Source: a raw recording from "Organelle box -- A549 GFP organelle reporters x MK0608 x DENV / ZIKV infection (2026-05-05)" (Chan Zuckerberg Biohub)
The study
Live A549 human lung adenocarcinoma cells, each well with one GFP organelle marker and one mCherry virus reporter, were imaged in 3D on a spinning-disk confocal. Across the collection, wells combine no infection or dengue or Zika virus with MK-0608, an inhibitor of viral genome replication, or its solvent DMSO.

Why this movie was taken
It is one of 16 fields of well G2, uninfected with DMSO, the vehicle control for MK-0608-treated and Zika-infected wells with the same marker. Top left: GFP-tagged G3BP1, a stress granule marker. Top right: label-free phase, one plane. Bottom left: mCherry reporter pAL17, a Zika translocation sensor; from general knowledge, such sensors are anchored in the endoplasmic reticulum and enter the nucleus once cut by viral protease. Bottom right: merge, GFP green, mCherry magenta. Four frames, at 0, 6, 12 and 18 h after the first; 0.353 µm per pixel. GFP is a maximum projection that may miss part of the cells' depth. Fluorescence is shown at gamma 0.7 with fixed contrast; the brightest parts can saturate. Bleaching, drift and focus are uncorrected. Cells can move, divide or detach unseen between frames, and fields may overlap.

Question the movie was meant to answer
Without virus or drug, how are G3BP1 and the reporter distributed in the cells, and does this, or the cells themselves, change over 18 h?

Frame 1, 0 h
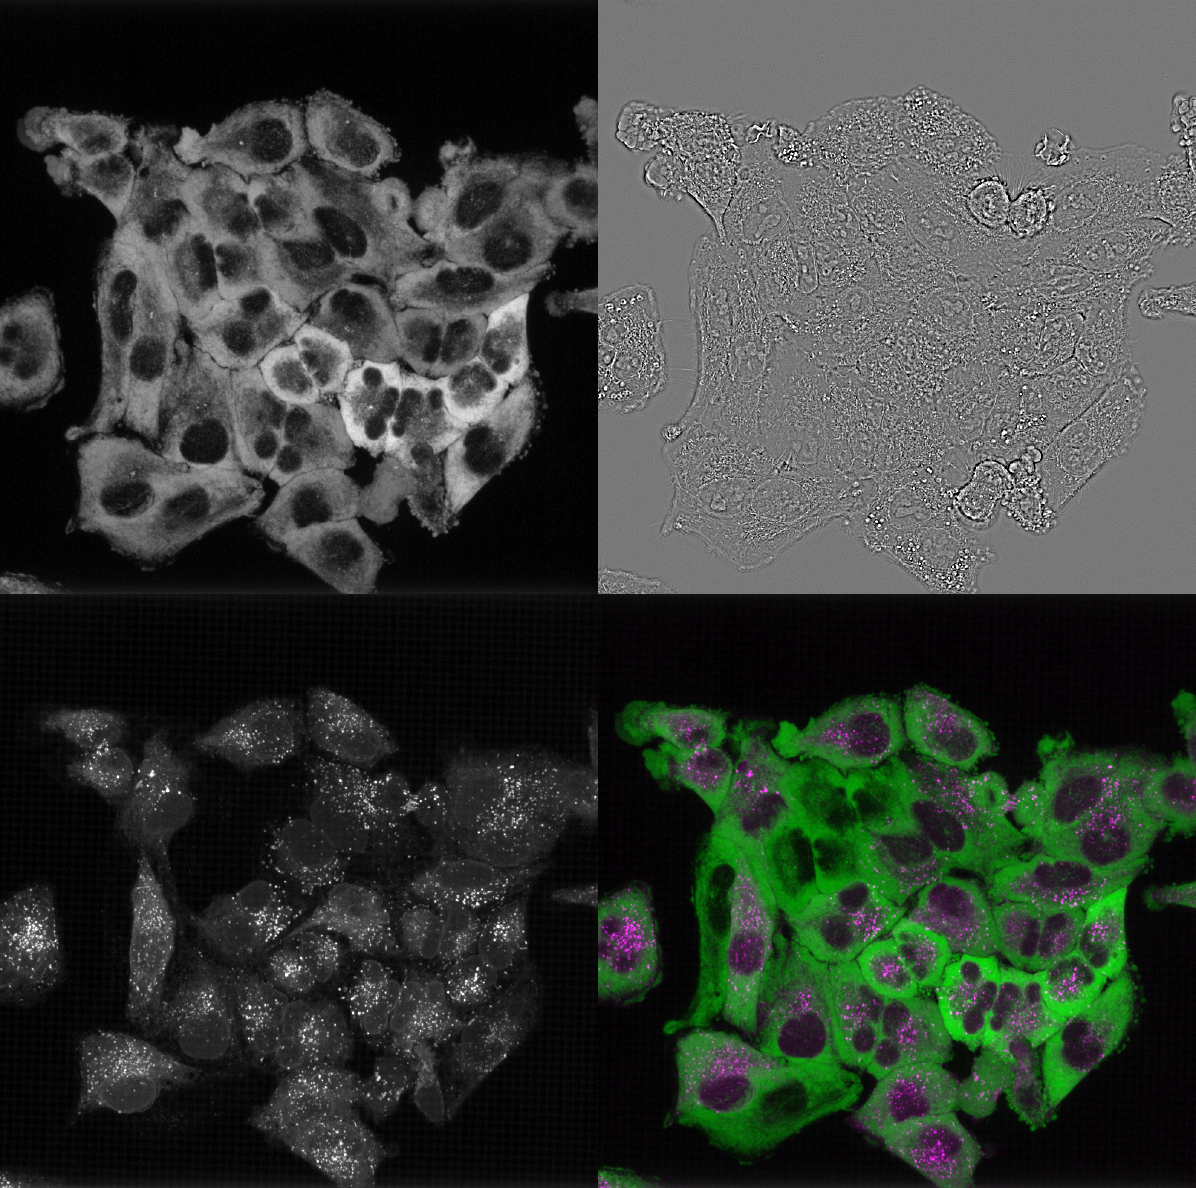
These A549 cells form an epithelial island with free edges, and their stress-response machinery is at rest. G3BP1 is a cytoplasmic RNA-binding protein. In other work, when stress halts translation initiation and releases mRNAs from polysomes, it crosslinks them into stress granules, which Zika virus can suppress [PMC6613768]. Here G3BP1 is spread through the cytoplasm and largely excluded from nuclei, with only sparse small specks, so nearly all of it remains dispersed. Its level differs between neighbours, probably through unequal transgene expression.

The Zika sensor should stay tethered to the endoplasmic reticulum until viral protease cuts it. Expressing cells show faint cytoplasmic signal, often a rim around the nucleus, and an even haze across the nucleus about as bright as the cytoplasm beside it; sensor-negative nuclei are nearly dark. The haze could be nuclear envelope and ER above and below the nucleus, or a little free mCherry inside, so it sets the virus-free background. The many bright puncta, often beside the nucleus, may be sensor turned over in lysosomes, where mCherry stays fluorescent, or aggregates.

Some cells are dividing. Near the upper edge two rounded cells touch, retraction fibres fanning from the cleft, probably just after cytokinesis; near the lower edge an hourglass-shaped cell has G3BP1 throughout and no dark nucleus, as expected in late mitosis. Other cells bleb at the edge and may be spreading, loosely attached or dying. Many lobed or split nuclei sit in matching neighbour pairs, which suggests recent division, although missegregation could also deform them.

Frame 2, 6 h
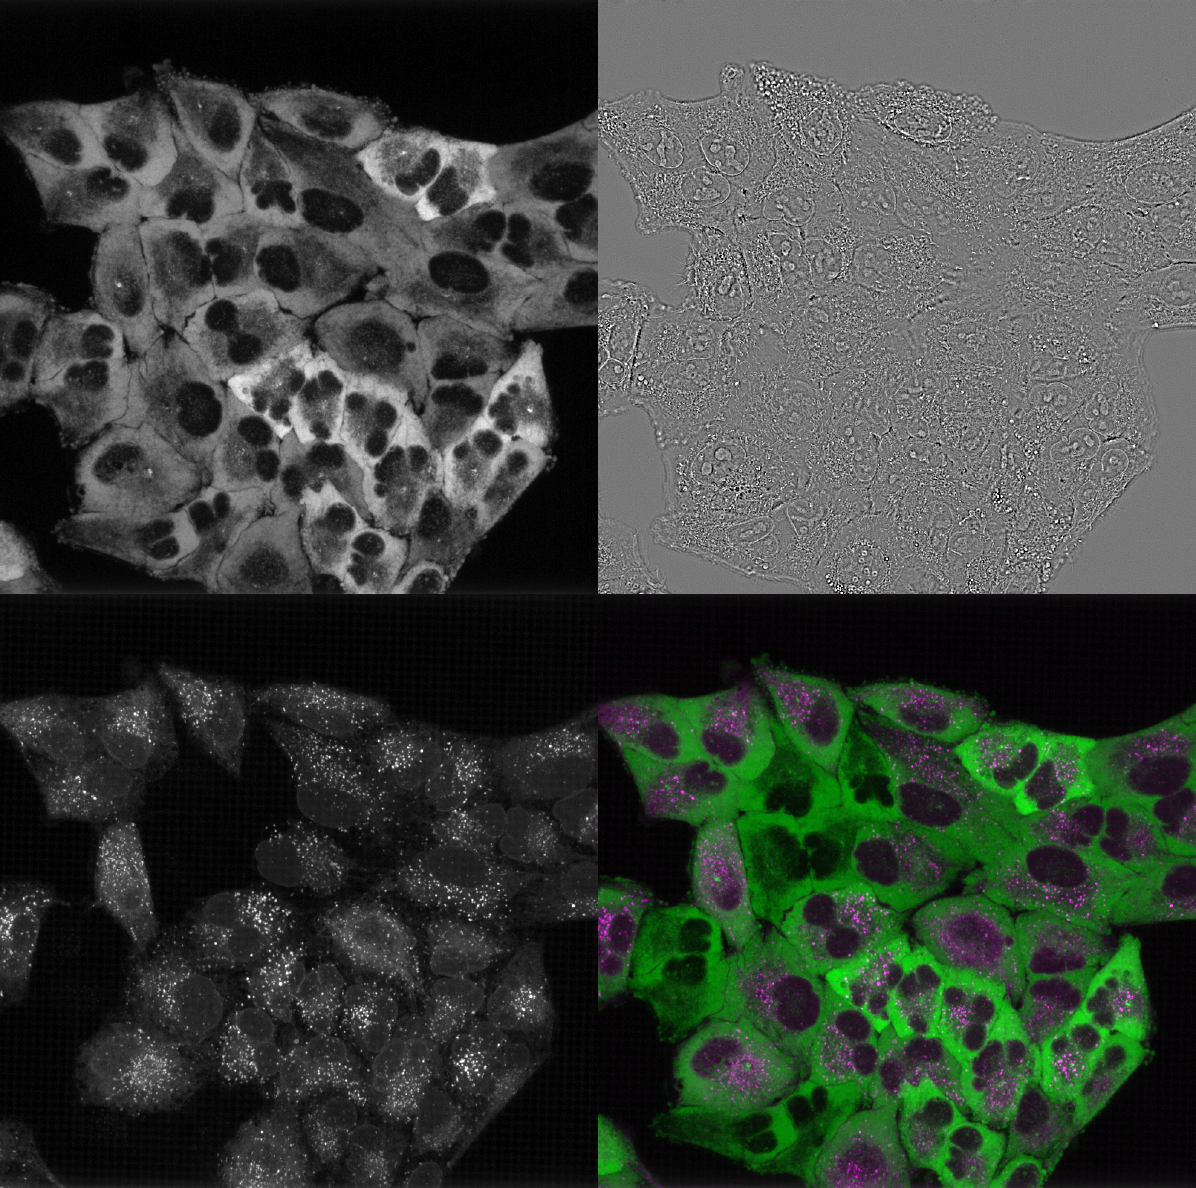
The island is growing and spreading, its cover rising from about 59% to 72% of the field, and some cells have probably divided between frames. At its left side, two sensor-negative cells with single nuclei at 0 h have each apparently been replaced by two sensor-negative neighbours with lobed or split nuclei. These are probably sisters, since daughters inherit similar transgene expression. Lobing so soon after division could reflect nuclear reassembly around unevenly gathered chromosomes, though missegregation fits too.

The rounded cells have gone. Where the touching rounded pair and the hourglass cell stood, two flat, G3BP1-rich neighbour pairs with lobed or split nuclei now lie, so these divisions have probably finished and the daughters respread. G3BP1 reads brighter in the flat pairs than in the rounded cells, so the match is inferred. The blebbing cells at the upper-left edge have apparently flattened as well; detachment of some cells cannot be excluded.

G3BP1 stays dispersed and cytoplasmic. A few cells hold one or two bright specks, often beside the nucleus, unlike the many granules expected in a strong stress response. Sensor puncta persist, and nuclei of expressing cells keep the same faint, even haze. One central cell has a stronger, reticular cytoplasmic haze, but its nucleus is dimmer than the cytoplasm around it, so the sensor there is still mostly outside the nucleus. Vehicle and imaging have not visibly stopped growth.

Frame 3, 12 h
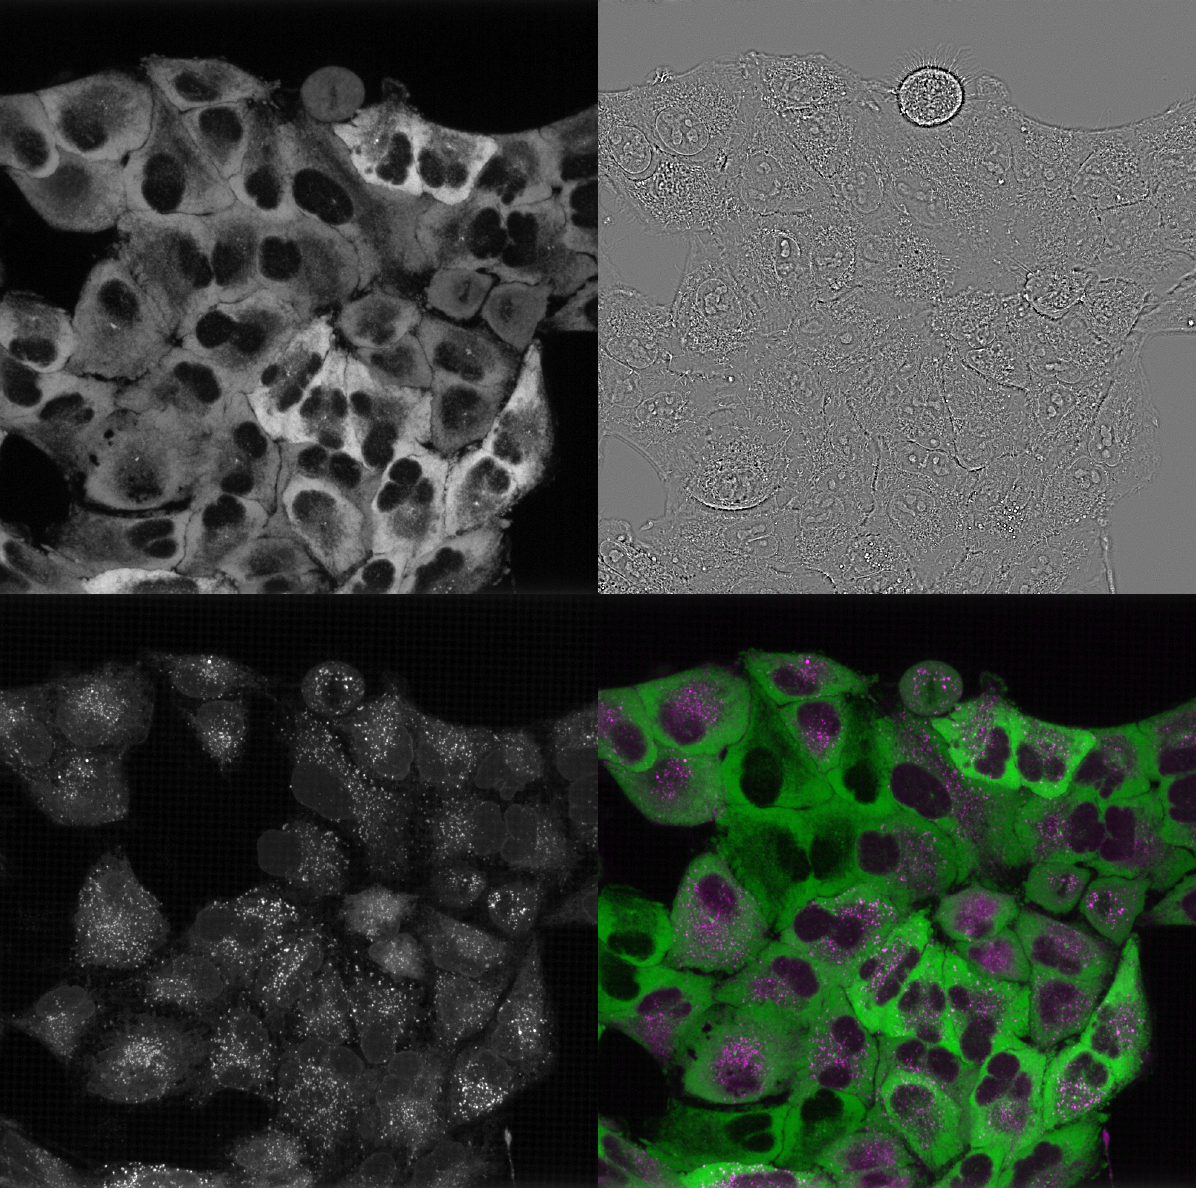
The island is still proliferating. A rounded cell at its upper free edge is in mitosis, probably metaphase: G3BP1 fills the cell except for a narrow central bar, as expected for aligned chromosomes after the nuclear envelope opens, and retraction fibres still radiate from it. The sensor puncta in this cell ring a clear central zone, as expected if vesicles are kept out of the spindle. On the right, two compact cells with small G3BP1-poor centres occupy the place of one large oval-nucleus cell, so they are probably newly separated daughters whose chromatin is still compact.

Several lobed nuclei in the upper-left sensor-negative pairs have become smoother, supporting transient postmitotic lobing there. Elsewhere, lobes persist, so missegregation or stable nuclear deformity remains possible.

The central cell with hazy sensor has apparently been replaced by two smaller, similarly hazy cells, probably daughters. Their haze peaks in the G3BP1-poor cytoplasm beside and between the nuclear lobes, while the lobes that can be made out are dimmer. This is what a cell rich in ER-bound sensor would show when compact, and not what nuclear entry would show.

Otherwise, sensor puncta persist, nuclei of expressing cells keep their faint even haze, and G3BP1 remains dispersed with few specks, showing no broad stress-granule response.

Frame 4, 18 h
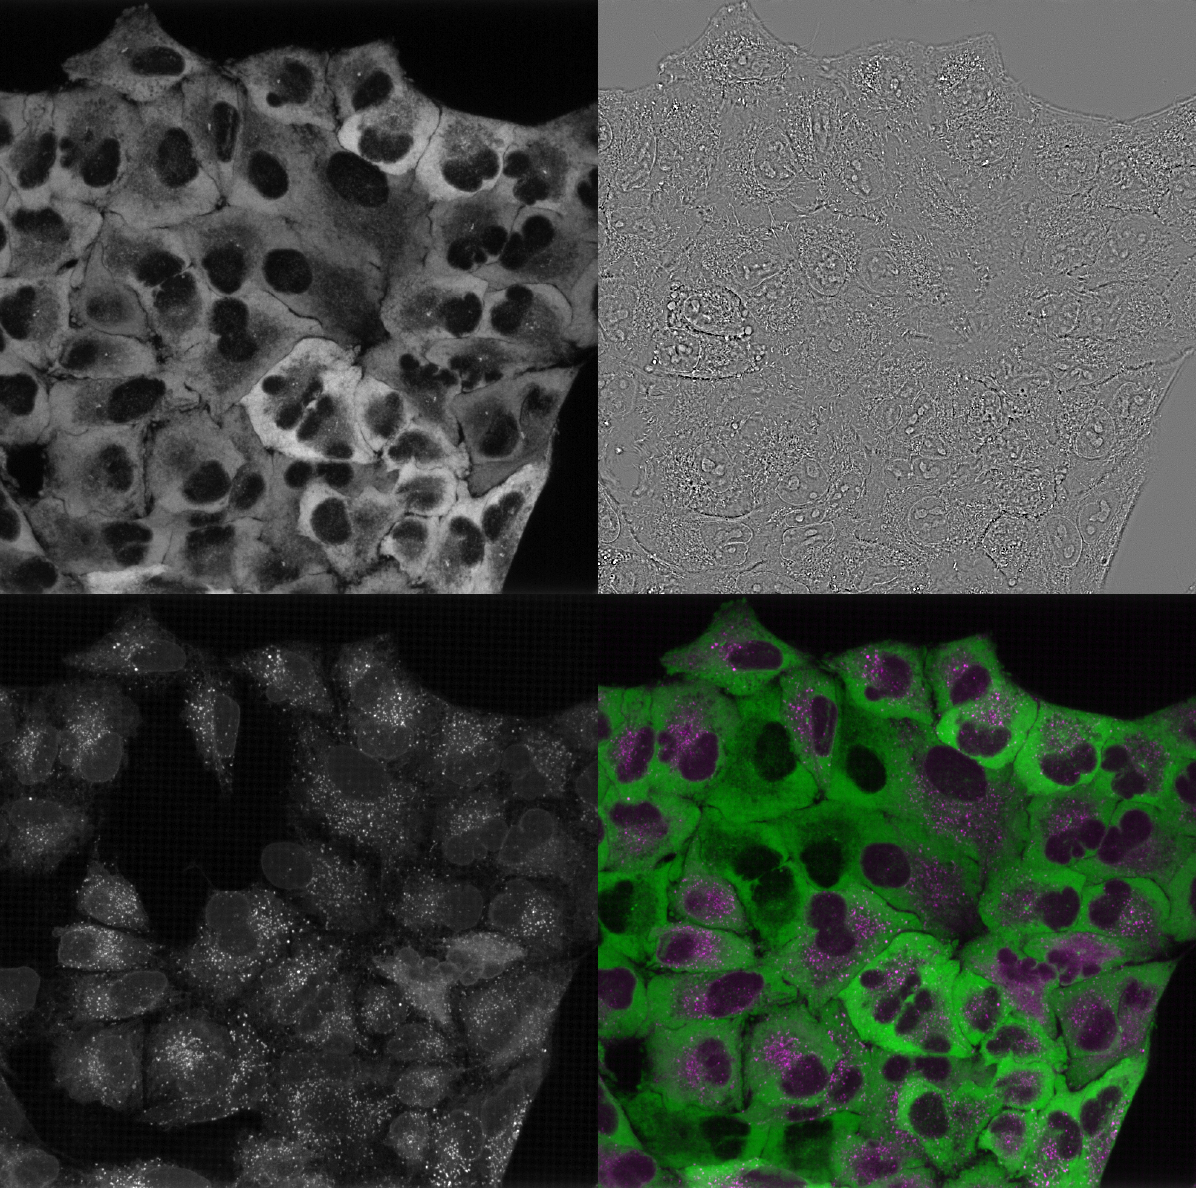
The island keeps dividing and spreading: it now covers about 85% of the field, and the gaps along its left side have largely filled. The metaphase cell has probably completed division: two flattened, sensor-positive cells now occupy the nearby edge. One has an oval nucleus; the other has a round G3BP1-free body about 4 µm wide beside its nucleus, with the same faint sensor haze. It may be a micronucleus, which would point to a missegregated chromosome, or a lobe still joined to the nucleus. Another large sensor-positive cell on the left has apparently been replaced by two compact, phase-bright cells, probably recent daughters.

The two compact daughters at the right have flattened, and G3BP1 is again clearly excluded from their nuclei, which are now lobed. The hazy daughters also have strikingly segmented nuclei, while a notched nucleus in a central cell has rounded. Lobing can thus follow division and sometimes resolve.

The hazy pair's nuclear lobes are now distinct, rimmed and about 30% dimmer than the sensor-rich cytoplasm around them, so nothing suggests cleavage. Across expressing cells, nuclear and cytoplasmic sensor stay about equal, as at 0 h. The puncta are still present but stand about a third less bright above their surroundings than at 0 h, and cytoplasmic G3BP1 is down about 17%; bleaching, dilution by growth or less stored sensor could each contribute. G3BP1 stays dispersed with sparse specks. Over 18 h, this uninfected vehicle control shows growth without a broad stress-granule response.

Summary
These uninfected A549 cells kept growing and dividing while most G3BP1 stayed dispersed in the cytoplasm, its usual state when translation is not broadly arrested. In other work, stress gathers G3BP1 and stalled mRNAs into granules. At 0 h the cells formed an island with free edges, a touching rounded pair and an hourglass-shaped cell, both probably finishing division, and a few blebbing cells. By 6 h flat pairs with lobed nuclei lay where those had been, and two sensor-negative cells had apparently given way to paired, probable sisters. At 12 h one edge cell was probably in metaphase, with G3BP1 throughout it except along a narrow central bar. At 18 h two flattened cells nearby were probably its daughters, one with a small body beside its nucleus that may be a micronucleus. Cover rose from about 59% to 85% of the field, through division, spreading or cells entering. The Zika sensor stayed in puncta, faint cytoplasmic signal, nuclear rims and a faint nuclear haze. Some nuclear lobes smoothed between frames while others persisted or appeared.

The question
The movie answers this well for overall distribution. In all four frames G3BP1 is mainly cytoplasmic, with sparse specks and uneven levels between cells. The sensor is punctate with weak reticular or perinuclear signal, and some cells show little or none. Expressing nuclei carry a haze about as bright as the cytoplasm beside them (median ratio 0.94 to 1.00), which does not rise over 18 h. Brightness does fall: puncta by about a third and cytoplasmic G3BP1 by about 17%. A second field of this well and one uninfected MK-0608 field fade similarly, so this is not specific to vehicle. In a Zika-infected field with the same markers, the nuclear ratio rose from 0.94 to about 3 and bright G3BP1 specks per area increased more than fourfold; neither happens here. The cells do change: they spread, divide and fill space. Six-hour gaps could hide transient granules or deaths, projection may miss material, and one field cannot represent the well.

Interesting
1. Nuclear lobing is common and partly reversible. It could reflect uneven postmitotic nuclear reassembly, missegregation or stable deformity; the possible micronucleus after a probable mitosis favours missegregation in that cell. I am confident of the lobes, less so of their cause. Imaging labelled histone and lamin every few minutes, with parental A549 as control, would separate these.

2. Many cells carry one or two G3BP1 specks, often beside the nucleus. They could be small condensates, centrosome-associated protein or aggregates. Their presence is fairly sure, their identity unknown. Co-staining for poly(A) RNA, TIA1 and γ-tubulin, plus cycloheximide, which dissolves classical stress granules, would test this. In other work A549 cells answer double-stranded RNA with RNase L-dependent G3BP1 bodies rather than stress granules [PMC10830107], so specks in infected wells need the same care.

3. The sensor has a nuclear background without virus, absent from sensor-negative cells. It could be sensor in the nuclear envelope seen face-on, or free mCherry. One probable daughter pair has a stronger haze, but mainly outside its nuclei, so higher expression is likely there. Single optical planes and blots for reporter fragments would tell. Sensor-poor cells form a contiguous patch through all frames and could not report infection, so cleavage should be scored only in expressing cells, as a rise above this background.

